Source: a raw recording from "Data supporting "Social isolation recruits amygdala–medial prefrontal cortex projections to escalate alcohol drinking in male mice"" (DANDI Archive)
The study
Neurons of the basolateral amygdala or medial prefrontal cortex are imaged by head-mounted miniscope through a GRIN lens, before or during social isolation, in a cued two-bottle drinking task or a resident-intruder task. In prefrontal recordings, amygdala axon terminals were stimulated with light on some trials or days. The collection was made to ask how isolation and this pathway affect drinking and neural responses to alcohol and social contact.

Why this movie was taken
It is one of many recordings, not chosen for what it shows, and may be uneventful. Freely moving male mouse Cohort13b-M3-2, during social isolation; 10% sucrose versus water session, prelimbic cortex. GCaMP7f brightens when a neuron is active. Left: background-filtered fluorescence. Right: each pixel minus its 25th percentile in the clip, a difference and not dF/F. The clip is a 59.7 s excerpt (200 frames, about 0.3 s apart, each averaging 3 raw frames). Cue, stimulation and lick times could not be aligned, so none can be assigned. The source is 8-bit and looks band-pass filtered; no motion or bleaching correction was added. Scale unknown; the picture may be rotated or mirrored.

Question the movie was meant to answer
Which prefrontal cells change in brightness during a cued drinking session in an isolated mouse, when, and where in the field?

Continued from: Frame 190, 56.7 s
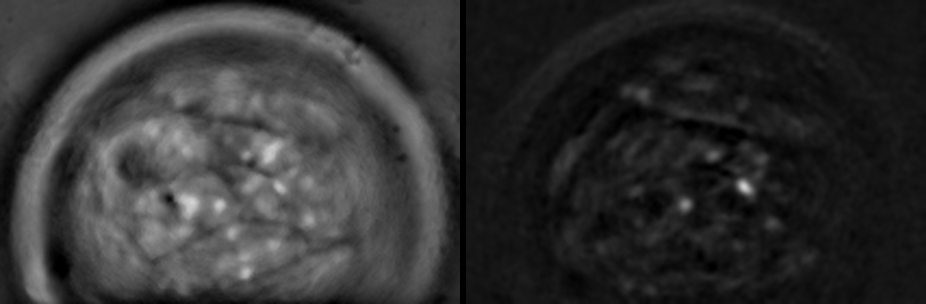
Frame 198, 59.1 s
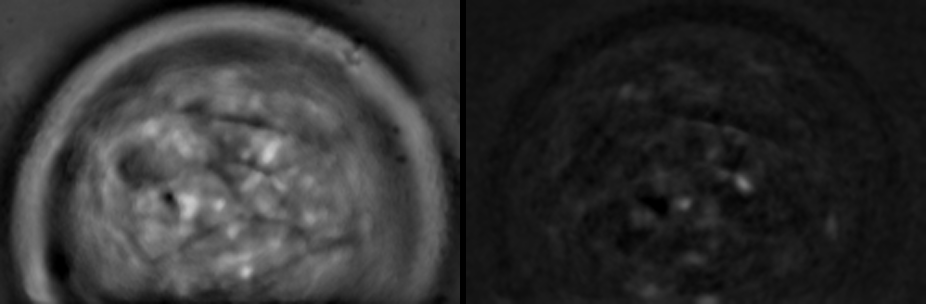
The prelimbic field ends the excerpt in a quiet phase, with the last strongly active neurons winding down and little new recruitment. The central cell that fired again near 55.8 s dims gradually from 56.7 to 59.1 s but stays the brightest, so calcium is clearing after its burst, perhaps with a few spikes continuing. The formerly dominant cell beside the large neuron persists as a weak, slowly fading signal. Two neighbours beyond the long vessel hold until about 58.2 s, then fade.

A small signal beside the central cell appears by 58.2 s and weakens by 58.8 s, either a brief burst in a neighbour or an active dendrite. A spot near the lens margin is new at 58.8 s and persists, but the vessel line returns then too, so movement could contribute.

The large neuron remains below its low level even at 57.6 to 58.2 s, when movement signals are weak. That supports low firing, although inhibition is still not shown.

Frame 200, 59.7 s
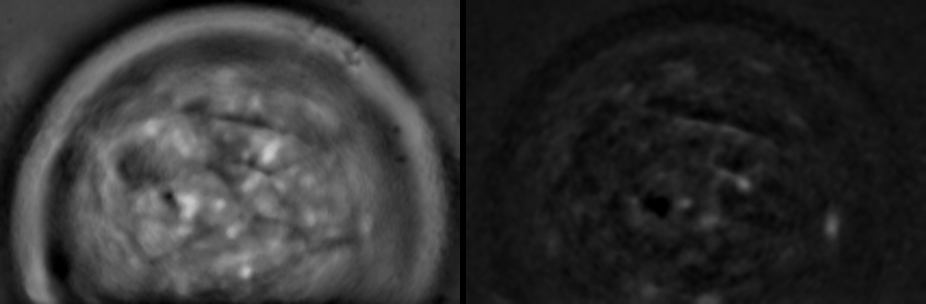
One prelimbic neuron near the lens margin is recruited as the excerpt closes, so the quiet phase is not quite the end of activity. Its signal is weak and steady from 59.1 to 59.4 s, then jumps by 59.7 s to rival or exceed the fading central cell. A spot also brightens there in the filtered fluorescence. I earlier allowed that movement might explain this signal; the compact jump now favours a burst, probably in a cell stretched by lens aberration, although the vessel line strengthens too. Its peak and decay fall outside the clip.

The central cell and the formerly dominant cell beside the large neuron keep dimming, consistent with calcium clearance and little new firing. The large neuron stays below its low level. A diffuse patch below the central cell becomes slightly more compact, but its activity is uncertain.

Over the minute, small, changing sets of neurons carry the activity, with some cells recurring; none can be tied to cue, sucrose or water.

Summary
Prelimbic neurons combine amygdala, thalamic, hippocampal and cortical input to help shape reward seeking. Spikes admit calcium, so GCaMP7f brightens quickly and fades as calcium clears. Here activity passed among small, changing sets of cells rather than rising everywhere. A few cells were elevated at 0 s, and handovers followed through 12 s. From 12.3 to about 20 s recruitment was heaviest: the large neuron beside the small dark spot, a compact central cell, cells beside the rounded dark area and beyond the spot, then several toward the margins. The large neuron peaked near 14, 22.5 and 31.8 s, the last being its largest episode. A separate neuron between it and the dark spot fired near 43.8 s. Two adjacent central cells fired together near 38 s; one of them was also active at 2 to 9 s, 49 to 51 s and 56 s. From 45.6 s the large neuron's other neighbour dominated, brightening to about 48.3 s, then faded. It matches a cell active at 0 s, so it was probably recruited twice. The field quietened after 56 s, until a lens-margin cell rose at 59.7 s.

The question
Partly. The movie shows which cells changed, when and where, but not why. Changing cells lay around the small dark spot, in the central group, beyond the long vessel and toward the lens margin and cropped edge. At 15.6 s many scattered cells are elevated; at 30.6 s mainly the large neuron and a lens-margin cell; at 47.1 s mainly the large neuron's neighbour; at 59.7 s a lens-margin cell while the large neuron is low. Nearly half of the detectable onsets fall between 12 and 30 s, an unevenness greater than independent firing would usually give. Within a second, onsets are no more clustered than chance. Compact signals that also brighten in the filtered fluorescence are the most secure; the tissue shifts very little, but faint diffuse patches and vessel-edge lines may still be movement. Without cue or lick times, a comparison state or cell identities, no change can be assigned to cue, sucrose, water or isolation.

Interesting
1. The large neuron rose three times, roughly 8 to 9 s apart, then never again, and from 51 s sat below even its own quiet level before the first rise. Its low-level reference matches that early quiet level, and the dip deepens as its bright neighbour fades, so neither the baseline nor filtering explains it well. Recurring drive followed by withdrawal of input or inhibition is possible; local bleaching or focus is not excluded. Three rises do not make a rhythm. Test with motion-corrected, demixed traces over the whole session, aligned to licks, and with interneuron imaging or silencing.

2. One central cell recurred with changing partners: with the cell above it near 2.4 and 6 s, with an adjacent cell near 38 s, and without either near 49 and 56 s. I am fairly sure it is one cell, because its position repeats, and unsure whether the pairings mean shared input or chance. Test for repeated pairing against time-shuffled traces, then by paired recording or two-photon stimulation.

3. The lens-margin cell active at 30.6 s and 34.5 s fires again at 59.7 s, at the same place. It may belong to a recurring ensemble. I am fairly sure of its identity; test by tracking its footprint across trials and sessions.

